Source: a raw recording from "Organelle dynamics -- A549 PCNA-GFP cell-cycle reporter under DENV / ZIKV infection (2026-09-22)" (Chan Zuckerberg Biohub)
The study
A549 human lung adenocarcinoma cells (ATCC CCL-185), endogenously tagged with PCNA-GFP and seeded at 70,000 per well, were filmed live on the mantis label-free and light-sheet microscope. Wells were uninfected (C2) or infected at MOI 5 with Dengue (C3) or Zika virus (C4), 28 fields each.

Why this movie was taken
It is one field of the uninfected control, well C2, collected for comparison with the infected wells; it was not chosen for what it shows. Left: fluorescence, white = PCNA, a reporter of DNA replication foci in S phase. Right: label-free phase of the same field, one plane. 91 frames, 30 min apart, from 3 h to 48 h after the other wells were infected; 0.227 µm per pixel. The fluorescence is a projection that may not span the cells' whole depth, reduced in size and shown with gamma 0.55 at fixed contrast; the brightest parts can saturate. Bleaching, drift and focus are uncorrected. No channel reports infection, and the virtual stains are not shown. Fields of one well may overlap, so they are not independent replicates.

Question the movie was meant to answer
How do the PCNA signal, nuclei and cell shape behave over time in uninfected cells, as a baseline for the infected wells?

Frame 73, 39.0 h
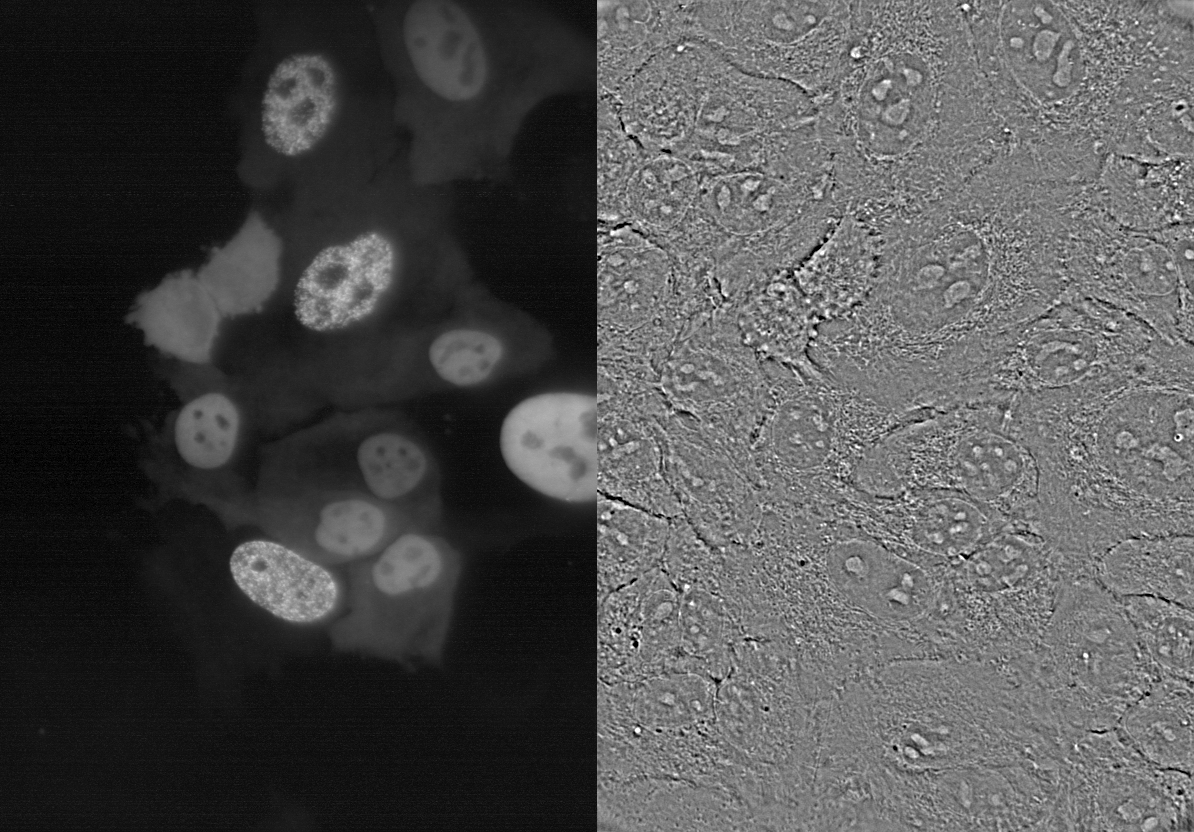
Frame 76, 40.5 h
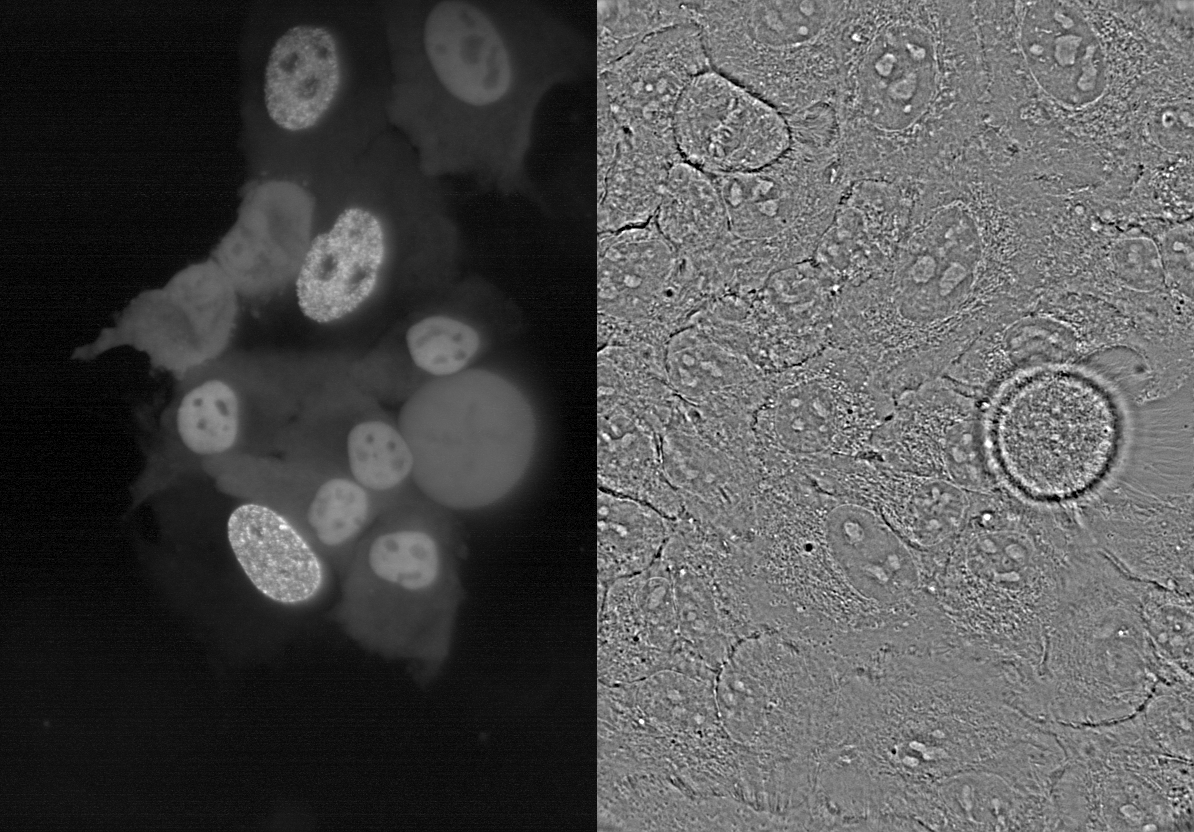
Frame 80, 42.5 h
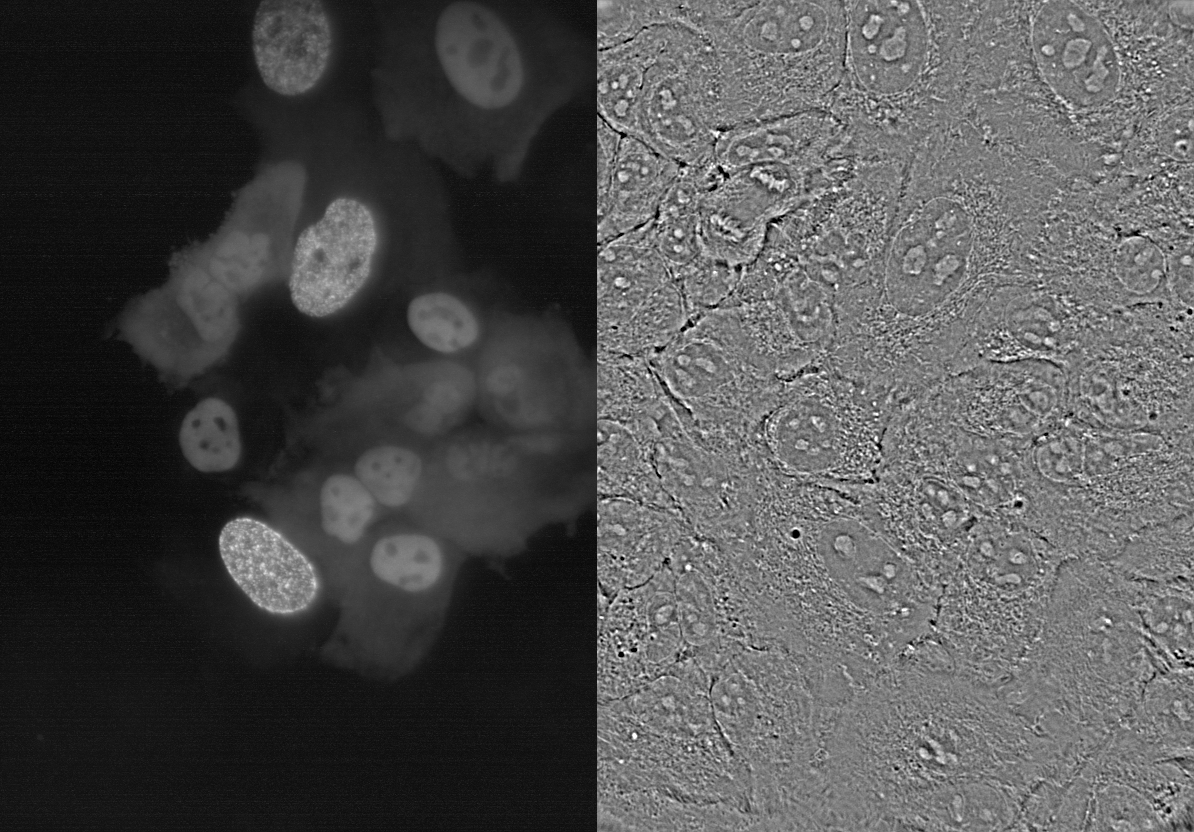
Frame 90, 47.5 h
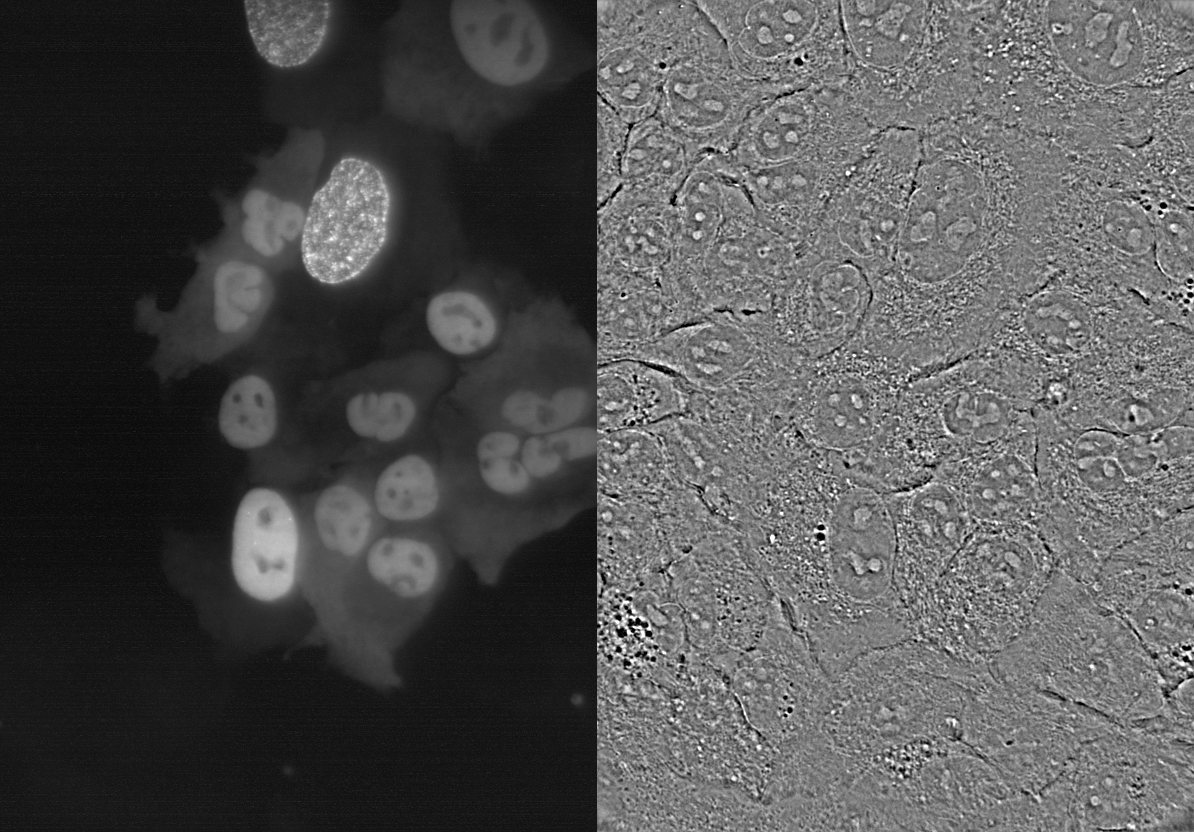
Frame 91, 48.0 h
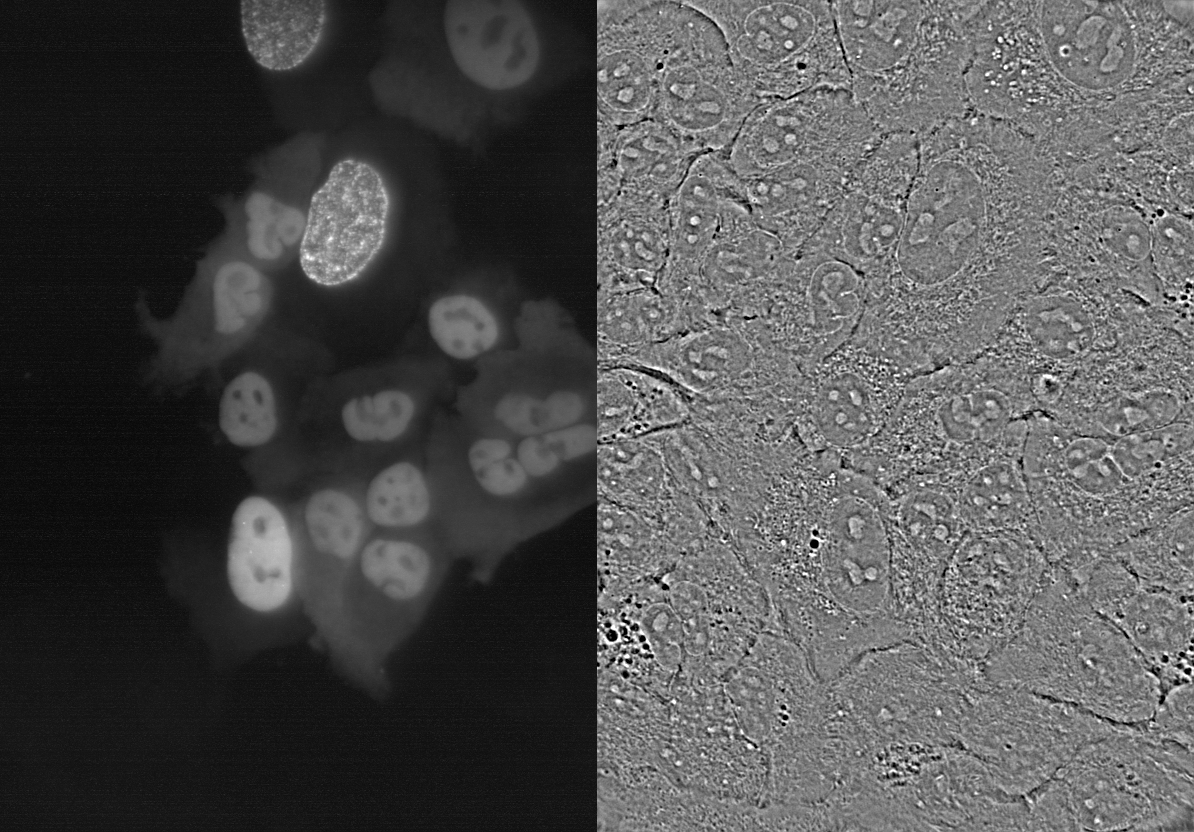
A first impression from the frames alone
Tripolar division of a giant cell in an uninfected well. PCNA-free lines meet inside one mitotic sphere at 40.5 h. Three PCNA-filled bodies joined at a three-way junction follow at 41 h, then three cells with lobed or multi-part nuclei and visible boundaries at 48 h. Extra centrosomes after genome doubling are the likely cause, but neither is labelled. The event shows that abnormal mitosis and lobed nuclei can arise here without virus.

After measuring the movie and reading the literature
Giant cell splits three ways without virus
In a well with no virus, one oversized lung cancer cell lined up its chromosomes in what looks like a four-armed cross and then split into three cells with lumpy or multi-part nuclei; why it did so is not shown.

Not testable here: spindle poles, centrosomes, DNA content and the minutes between metaphase and cleavage. What follows rests on 1 event in 1 cell, seen in 1 of 6 movies opened.

What is seen. An unusually large nucleus at the right edge of this uninfected field passes through late S phase, loses most replication foci by about 38 h and enters mitosis near 40 h. At 40.5 h it is one closed sphere; by 41 h it is three bodies meeting at a point, and the borders persist to 48 h. Its circle fit is 33 µm across, 2.7 to 4.4 times the volume of three control spheres, though only 1.5 times a fourth whose fit was unstable.

Plate shape. PCNA is excluded from condensed chromosomes (established knowledge), so plates look dark. Five of six control spheres show one line; the sixth is unclear. The giant cell shows four valleys about 90 degrees apart in two tests, but a stricter first test passed only two. The first reader's "tripolar" fits the cleavage; the metaphase looks more like four poles (0.78).

Cleavage. Two of three boundaries match plate arms within 6 degrees, the third is 30 degrees off. No fourth boundary appears at 41 h near the weakest arm, but weak fourth valleys appear at 41.5 and 42 h. The lower body holds 42% of the PCNA and has two nuclear groups; its nuclear area is only about 1.2-1.3 times the upper right cell's, and the other daughters are lobed too. So two poles kept in one daughter is the leading guess (0.45), not a result; pole coalescence and a tilted tripolar spindle remain open.

Projection. Superposition in the fluorescence projection could turn tilted or stacked plates into a cross. It could not make the three bodies, which the single-plane phase image also shows.

Other movies. None of 5 (4 uninfected, 1 Zika, no dengue) showed a clear one-into-three split; two look-alikes were neighbouring divisions. Mitoses leaving multi-part nuclei occurred in 2 of 4 other uninfected fields and in the Zika field. So such mitoses and nuclei do occur in this well without virus; no rates were measured. This matters only as a caution, since Zika and dengue are reported to raise centriolar foci, with multipolar spindles after Zika.

Known. The record has no paper. A live tetrapolar metaphase ending in three daughter nuclei is published in HEK293, and multipolar mitosis with failed cytokinesis is well described. What is left as new is one example in A549.

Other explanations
1. Four poles, two of which coalesced before anaphase (tripolar anaphase): about 25%. Same three bodies; 30-min sampling cannot separate it from furrow failure. Two well-separated nuclear groups in the lower daughter mildly favour furrow failure.
2. Tripolar spindle whose plates look like a cross in projection: about 20%. Explains three bodies and a PCNA share nearer one third, and the strict test's failure on the downward arm; against it, four valleys about 90 degrees apart in two tests.
3. Partial fourth furrow that regressed: included in the furrow-failure reading; the f79 valley near 102 degrees would fit it.
4. A neighbour supplied one body: about 2%. One closed sphere at f76 becomes three bodies in place, and neighbouring nuclei are still present.
5. Bipolar division followed by a second cleavage: about 1%; all three boundaries are present at f77.
6. Imaging light stress as trigger: about 10% (a cause, compatible with 1-3); not testable here. The cell was already large.
7. Origin of the giant genome (failed cytokinesis, endoreplication, fusion, slippage): cannot tell; it enters from outside the field.

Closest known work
PMC2289843 (opened, passages read): nearest. Fig. 1F caption: live H2B-GFP HEK293 going from a tetrapolar metaphase through a tripolar ana-telophase to three daughter nuclei. Same: four-pole plate ending in three. Differs: HEK293 with DNA label and 3D reconstruction; here A549, PCNA only, three cell bodies, one with two nuclear groups. Left as new: only the example in this line and in this uninfected control.
PMC13325660 (opened, passages read): spontaneous multipolar mitosis with polyploid products, linked to cytokinesis failure during or after tripolar mitosis; no A549 match among passages returned.
PMC6721694 (opened, passages read): polyploid cells from failed cytokinesis or fusion divide multipolarly; cites 97% of binuclear HeLa forming stable tri- or tetrapolar spindles giving three or four daughters. Differs: heat stress.
PMC5303270 (opened, passages read): Zika raises supernumerary centriolar foci in HeLa, RPE-1 and CHME-5 and multipolar spindles in HeLa and CHME-5; similar phenotypes with dengue in HeLa.
PMC6199859 (abstract only): A549 polyploid giant cells made by staurosporine divide again after drug removal.
PMC4891019 (abstract only), PMC3071733 (abstract start): chrysotile-induced multipolar mitosis.
PMC11287020 (opened): A549, tetrapolar and three daughter not found.

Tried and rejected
Automatic watershed of the three bodies leaked; replaced by hand outlines. First circle fit of the f76 sphere drifted because neighbours touch it; replaced by a right-side fit. Main f64 gave inconsistent radii (54.0 and 62.7 px) and is reported, not relied on. Control crop other4 f66 missed its cell. First angular profile with a strict threshold passed two arms per centre; the later valley tests were run after seeing the cross, so they are not blind. Apparent three-body scenes rejected: other3 f88-91 is two neighbouring spheres dividing; main f62-68 is two adjacent cells dividing in turn; other3 f55-85 is one plate and two daughters. DNA content was not estimated because PCNA amount is not DNA amount.

